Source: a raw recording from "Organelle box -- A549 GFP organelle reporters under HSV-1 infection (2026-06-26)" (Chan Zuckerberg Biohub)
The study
Live A549 human lung adenocarcinoma cells, each well carrying one GFP-tagged organelle marker, are filmed either uninfected or infected with mCherry-tagged herpes simplex virus 1 at MOI 3, on a spinning-disk confocal.

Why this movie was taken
It is one field of the uninfected control (well A5), one of nine control fields with this marker, to compare with 32 infected fields (wells B5 and C5). It was not chosen for what it shows and may be uneventful. Four panels show the same field: top left, GFP-tagged G3BP1 (a marker for stress granules), a maximum projection that may not span the cells' whole depth; top right, label-free phase, one plane; bottom left, the virus's mCherry channel, one plane; bottom right, Hoechst (DNA), one plane. There are 7 frames, at 0, 3, 6, 9, 12, 15 and 18 h after virus was added to the infected wells; no virus was added here. Scale 0.352 µm per pixel. Contrast is fixed, fluorescence has gamma 0.7 and the brightest parts can saturate; bleaching, drift and focus are not corrected. Cells can move, divide or detach unseen between frames. Fields of one well may overlap and are not independent replicates.

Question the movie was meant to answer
Without virus, how do the G3BP1 signal, the cells and their nuclei look over 18 h, and does anything change?

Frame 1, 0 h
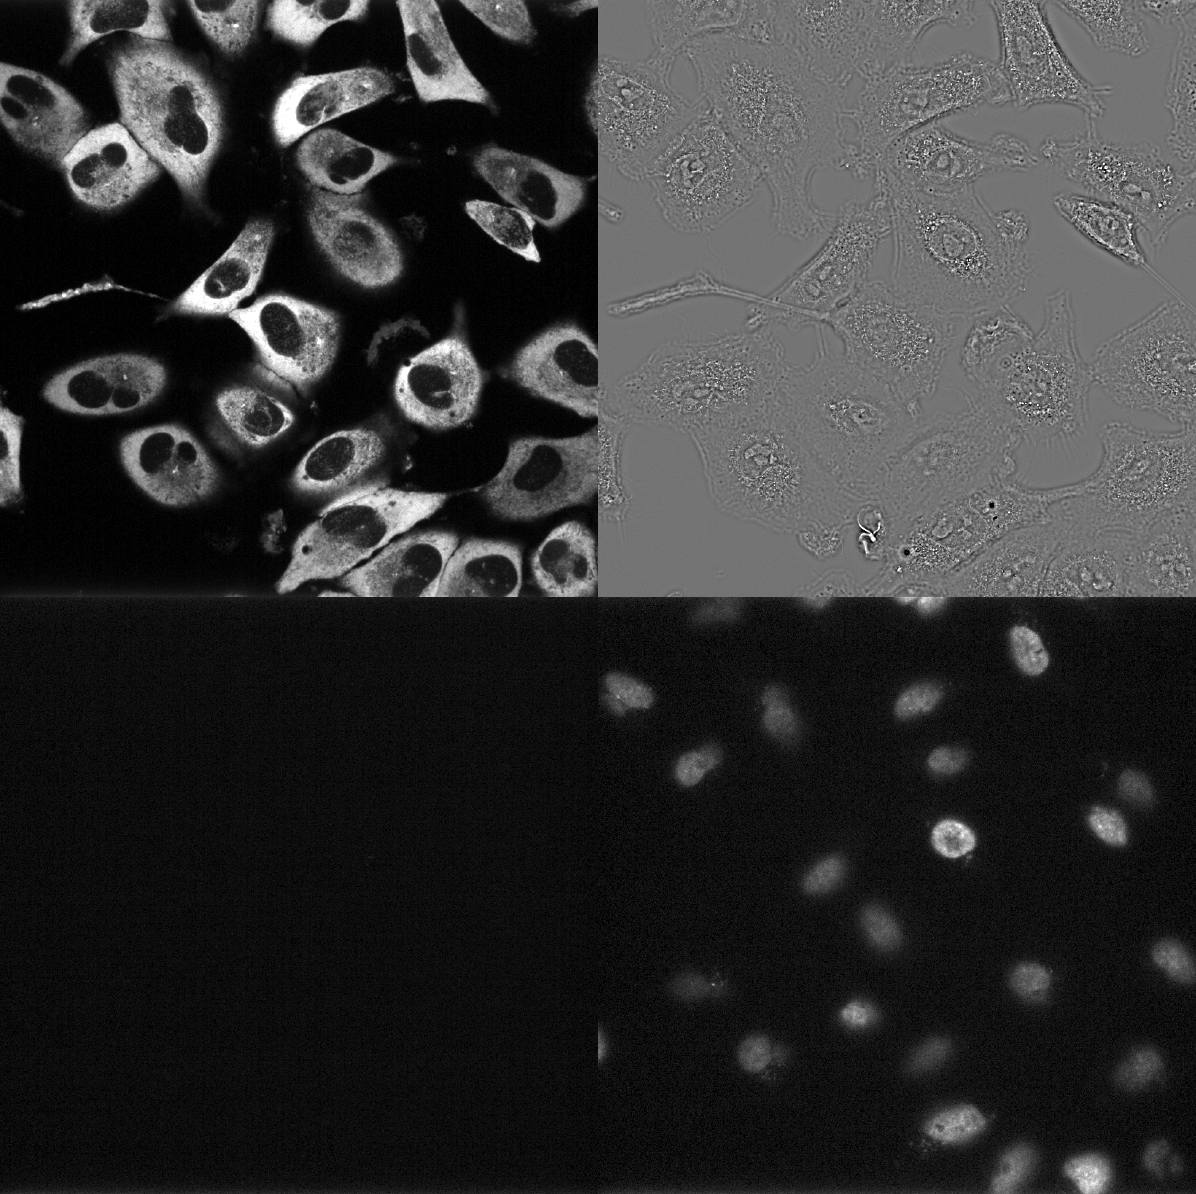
These A549 lung carcinoma cells carry GFP-tagged G3BP1, an RNA-binding protein that is normally dispersed through the cytoplasm. In other work, when stress blocks translation initiation, often through eIF2α phosphorylation, mRNAs released from polysomes bind G3BP1, and it condenses with them into stress granules. The infected wells ask whether HSV-1 triggers or suppresses that switch; this uninfected field shows what culture and repeated imaging do on their own.

At 0 h the cells look unstressed by this measure. G3BP1 fills the cytoplasm smoothly and is largely excluded from nuclei, with no clusters of bright granules. The few isolated specks near nuclear notches are too sparse to call a stress response. Brightness differs between cells, probably through unequal reporter expression and cell thickness. The mCherry channel is dark, as expected without virus.

The cells are spread and subconfluent, with room to move and divide, and one thin G3BP1-containing process is probably a trailing extension or a remnant. Several nuclei are lobed or split into unequal parts, outlined by G3BP1 exclusion, so irregular nuclei here predate any treatment. One central cell has bright, coarse-textured Hoechst and a poorly defined G3BP1-free nucleus; it may be entering mitosis, which the next frame, 3 h later, may not resolve.

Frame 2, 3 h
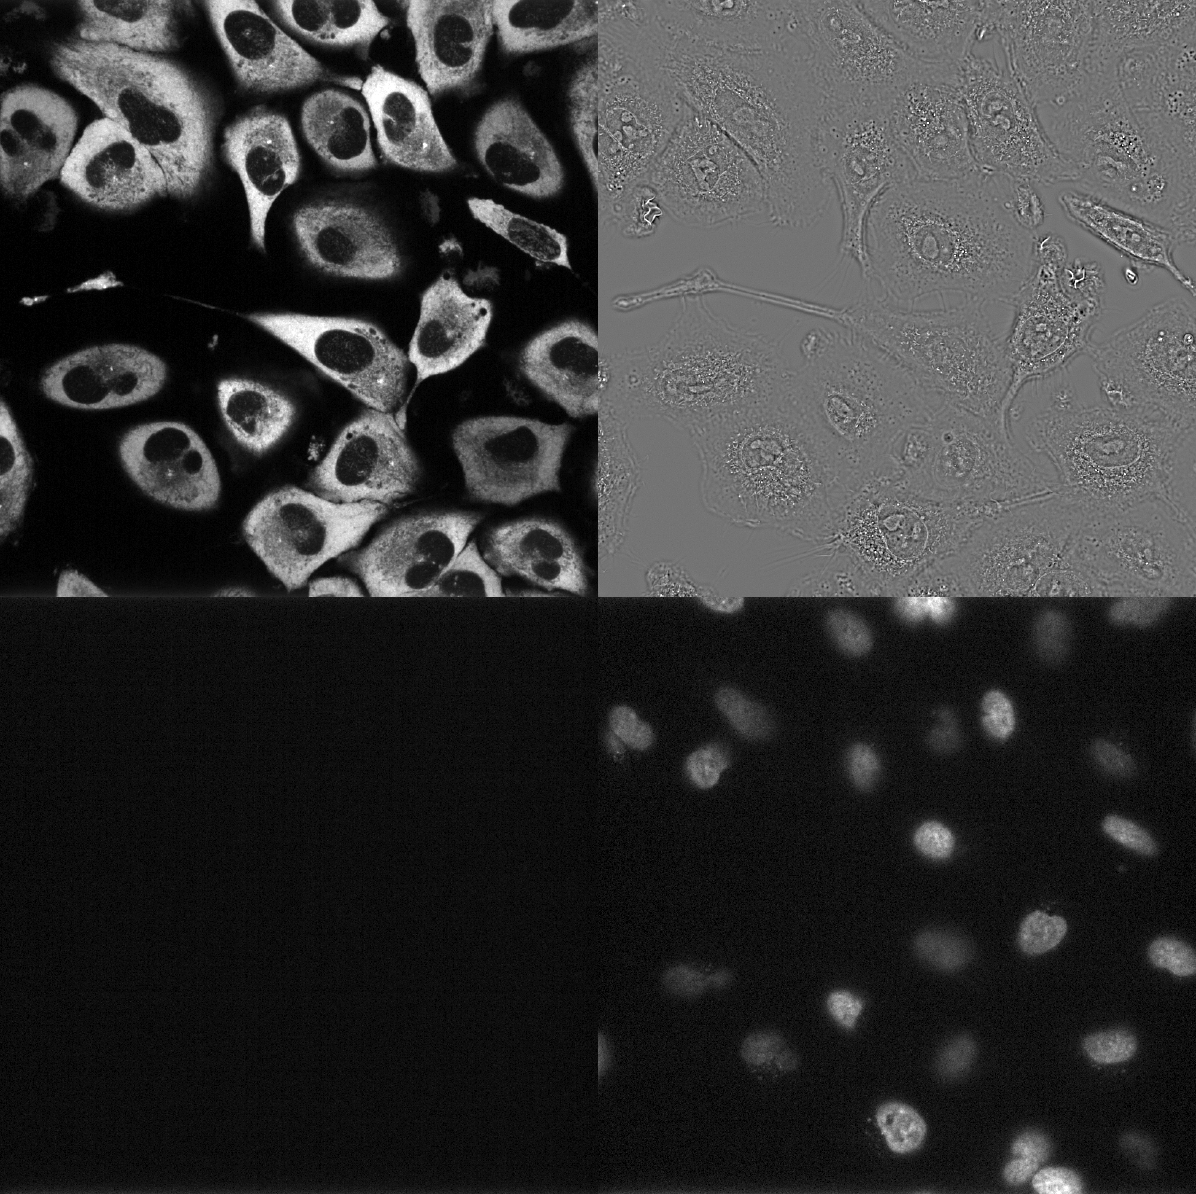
The cells spend these 3 h migrating and reshaping, with no visible stress-granule response. G3BP1 stays smooth in the cytoplasm; several cells have one or two bright specks beside the nucleus, often near a notch. These may be reporter aggregates or a local structure, but scattered single specks are not the numerous granules expected when translation initiation is blocked. mCherry remains dark.

The long process now clearly reaches a cell whose nucleus has moved about 23 µm away from it while the far end stays anchored, so it is probably a trailing tail that adhesions have not released. A neighbour has crawled off roughly at right angles to this path, drawing out a shorter tail, so the cells are not moving in a common direction.

The central cell I suggested was entering mitosis is still single and spread, with smoother Hoechst and a sharply G3BP1-free nucleus, which weakens that reading; focus or overlying cytoplasm could explain its earlier look. Two cells with split nuclei keep that shape and barely move, so this irregularity is lasting.

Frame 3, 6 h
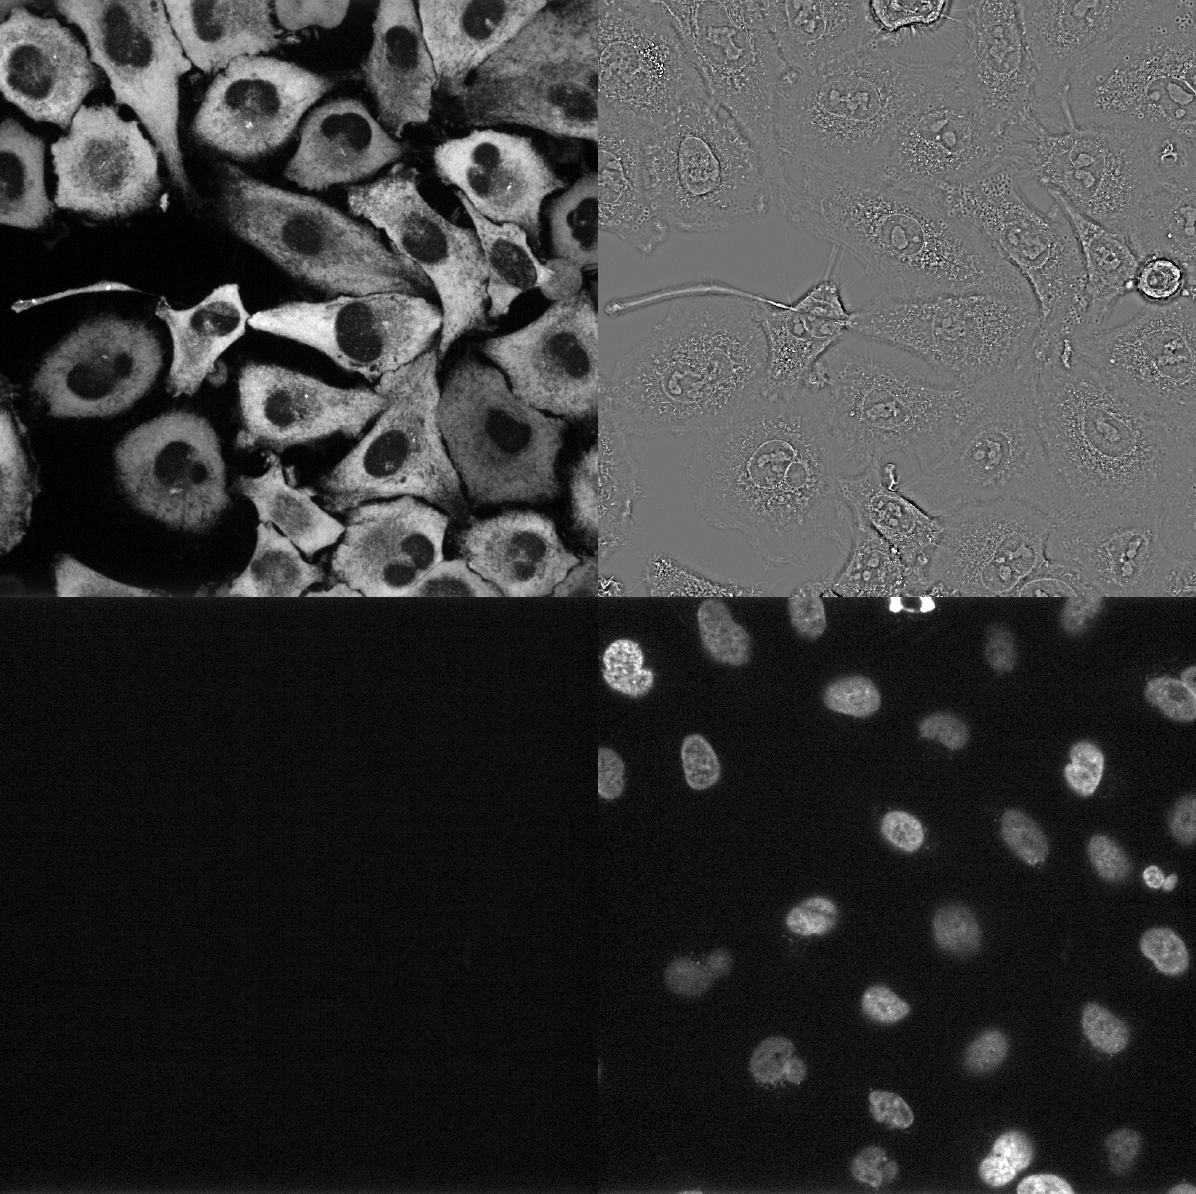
The cells crawl into the gaps and begin to divide, with no stress-granule response. G3BP1 stays smooth, with only the same sparse juxtanuclear specks; mCherry remains dark. The G3BP1 outlines have widened more than the cells have: the two split-nucleus cells cover about the same area in phase as at 3 h, so part of the apparent spreading is the imaged plane lying nearer the thin cell margins.

At the field edge, a rounded cell held by retraction fibres carries two intensely bright chromatin masses with a shallow furrow between them, so it is probably in late anaphase or early cytokinesis; a thin Hoechst link between the masses may be a chromatin bridge, though the edge cuts the view. Where one large cell with coarse Hoechst lay at 3 h, two small cells now sit pressed together. They are probably its daughters, and G3BP1 is poorly excluded from their nuclei. A larger cell elsewhere shows the same weak exclusion over an intact nucleus, perhaps because cytoplasm overlies it.

The long tail has not visibly detached: in phase it still runs to a small cell, crosses over or under its nucleus, where Hoechst shows a groove, and meets the tapered rear of the cell that drew it out.

One small rounded body contains two or three compact, bright Hoechst pieces, which suggests apoptosis: occasional death occurs without virus. The two split-nucleus cells persist.

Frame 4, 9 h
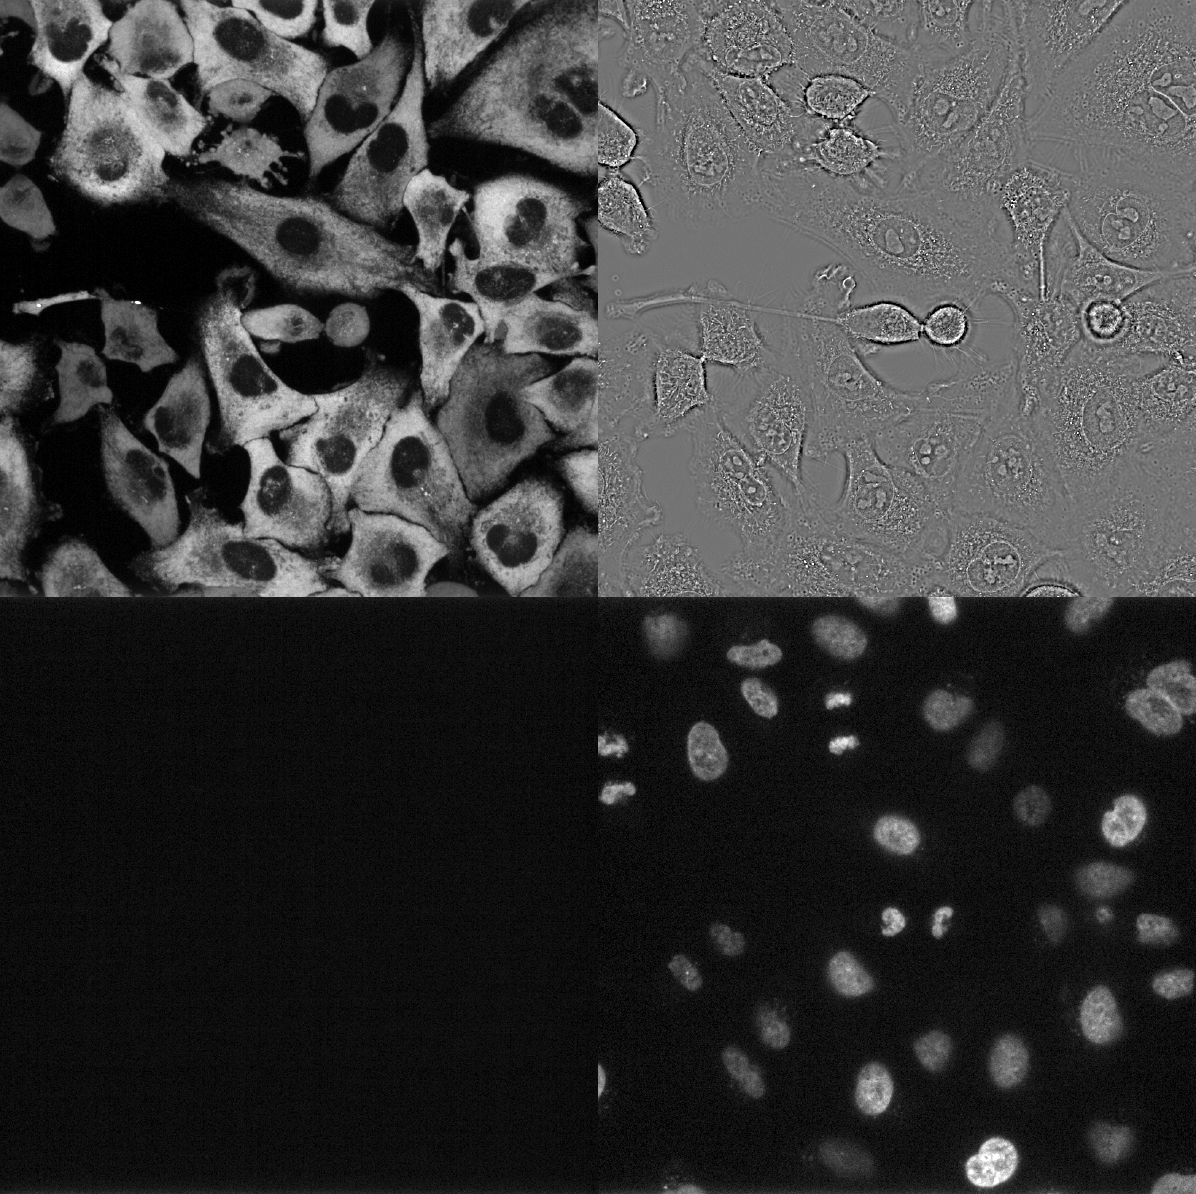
The culture is proliferating. Three cell pairs, two in the interior and one at the field edge, are in late division, with paired compact chromatin masses and narrow waists between still-rounded or partly spread daughters. Prophase through anaphase passed between frames, as fits mitosis lasting about an hour in many cultured lines. The central pair lies where the long-tailed cell was, and one daughter tapers onto the same persistent strand, so that cell probably divided without letting go of its tail. This daughter is elongating while its sister is still round, so respreading is not synchronous. G3BP1 is less sharply excluded over the small reforming nuclei than in interphase neighbours in the same frame, probably because the envelope has only recently resealed and the cells are thick.

The two split-nucleus cells are gone. Four smaller, similarly dim cells lie in their place, one pair still joined by a thin bridge, so both probably divided; one likely daughter has a lobed nucleus, so a split nucleus did not prevent division. A small, closely apposed pair near the upper dividing cells has probably also just separated.

G3BP1 stays smooth with sparse specks, so division proceeds without a stress-granule response. A probable apoptotic body persists with fainter Hoechst, and mCherry remains dark.

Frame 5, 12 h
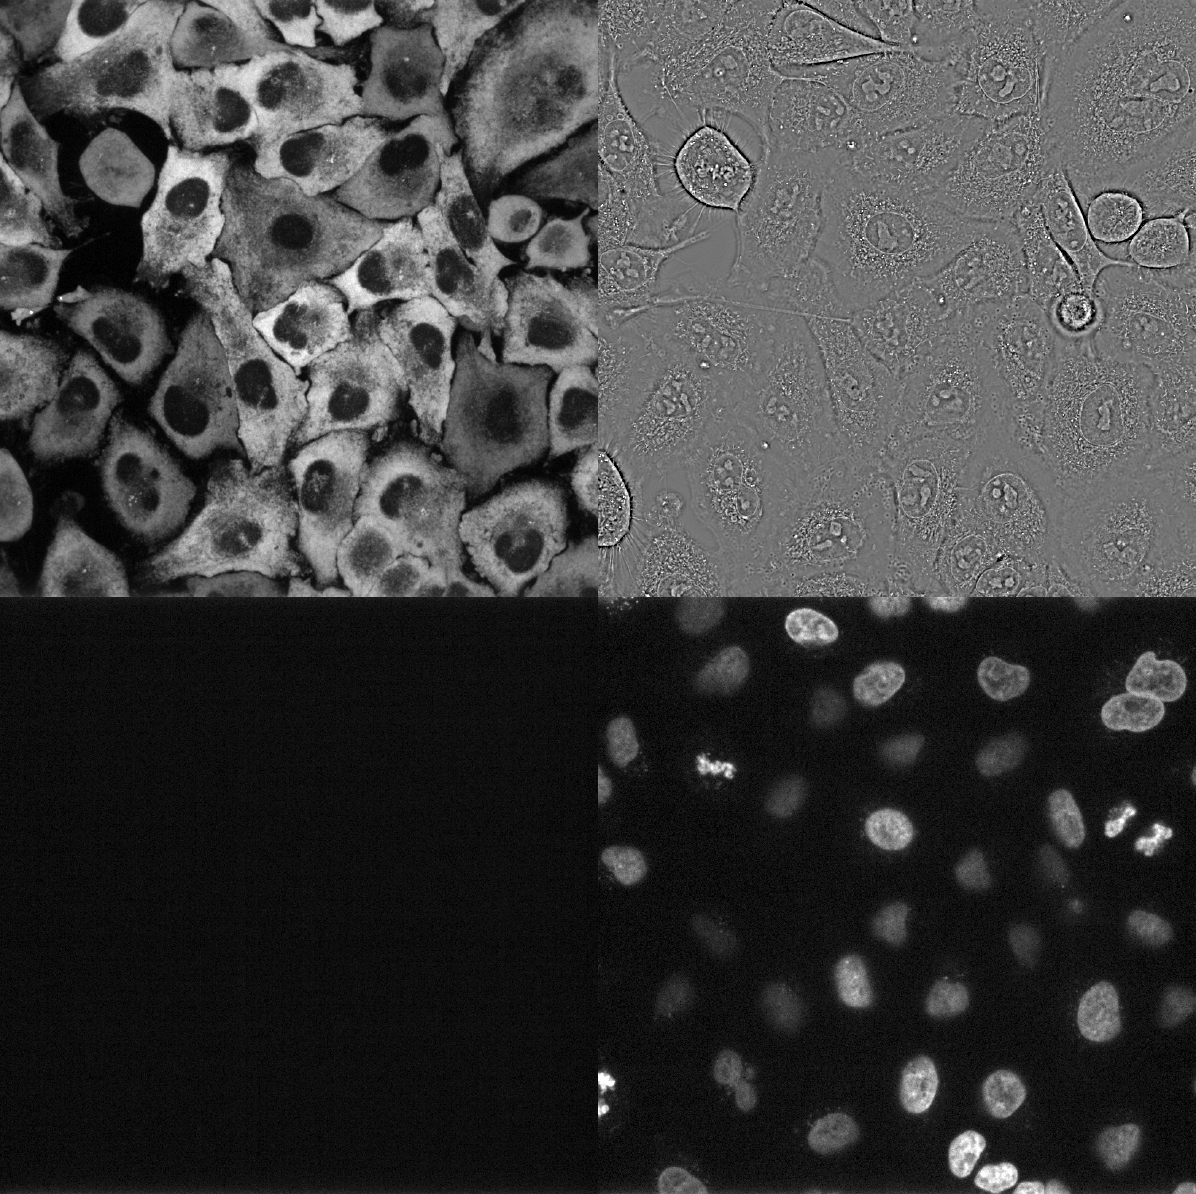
The cells that divided before 9 h are finishing mitotic exit while others enter it, so proliferation continues unsynchronised. The four dim daughters have enlarged, flattened and regained sharply G3BP1-free nuclei, which supports the idea that the weak exclusion at 9 h was a passing effect of newly resealed envelopes and thick cells. One of them now has a nucleus of separate lobes plus a small extra body, perhaps a micronucleus, so irregular nuclei persist through division. The central pair has probably respread too, helping close the gap.

A rounded cell held by retraction fibres has chromosomes in a ragged plate, probably prometaphase or metaphase; G3BP1 fills it without a nuclear void, as expected after envelope breakdown. A rounded pair near the opposite edge is in late division, and a cell cut by the field edge has condensed chromatin.

G3BP1 stays smooth with sparse specks even in mitotic cells, so no stress-granule response. The probable apoptotic body remains, and mCherry stays dark.

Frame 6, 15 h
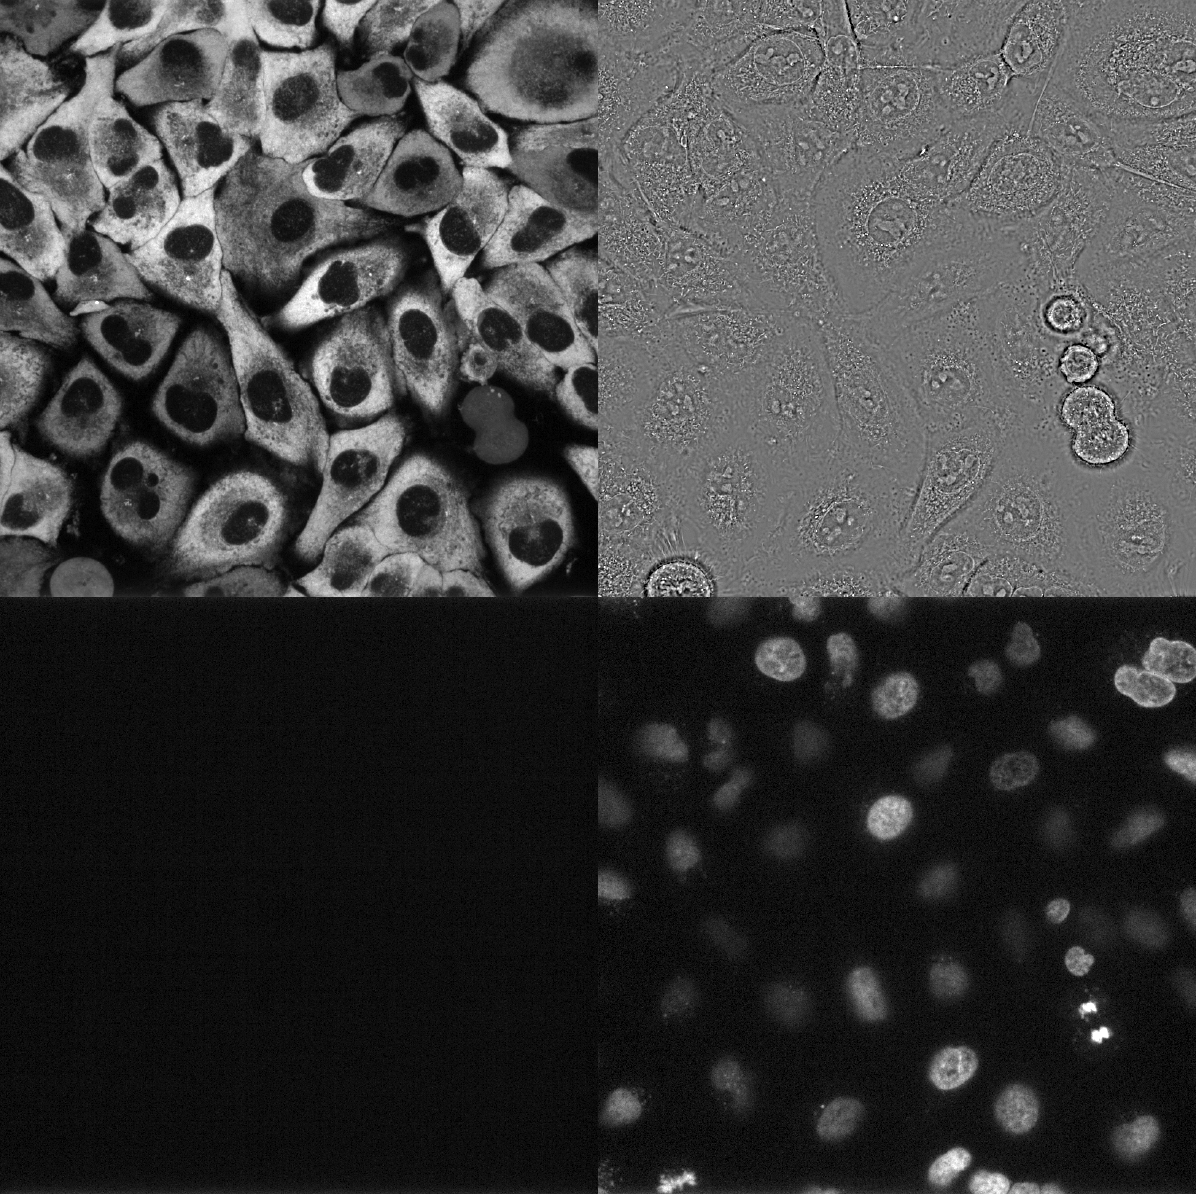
Division is now filling the monolayer while more cells enter mitosis. Where the cell with the ragged chromosome plate lay at 12 h, two spread neighbours now occupy much of the gap. They are probably its daughters, and both have lobed or constricted nuclei, perhaps from uneven chromosome segregation or reassembly. The weakly labelled, flat cell near the opposite side has gone from interphase to a waisted pair with two compact chromatin masses within 3 h, so it rounded up, separated its chromosomes and began cytokinesis between frames. Another cell near the field edge is round with condensed chromosomes.

The cell with a possible micronucleus keeps two G3BP1-free lobes and a small separate void, so this nuclear defect is stable, although Hoechst does not clearly resolve the small body.

Two small round bodies with compact Hoechst now sit beside the dividing pair, where one was clear before, suggesting further sporadic death or fragmentation. G3BP1 remains smooth with sparse specks, and mCherry stays dark: growth continues without a stress-granule response.

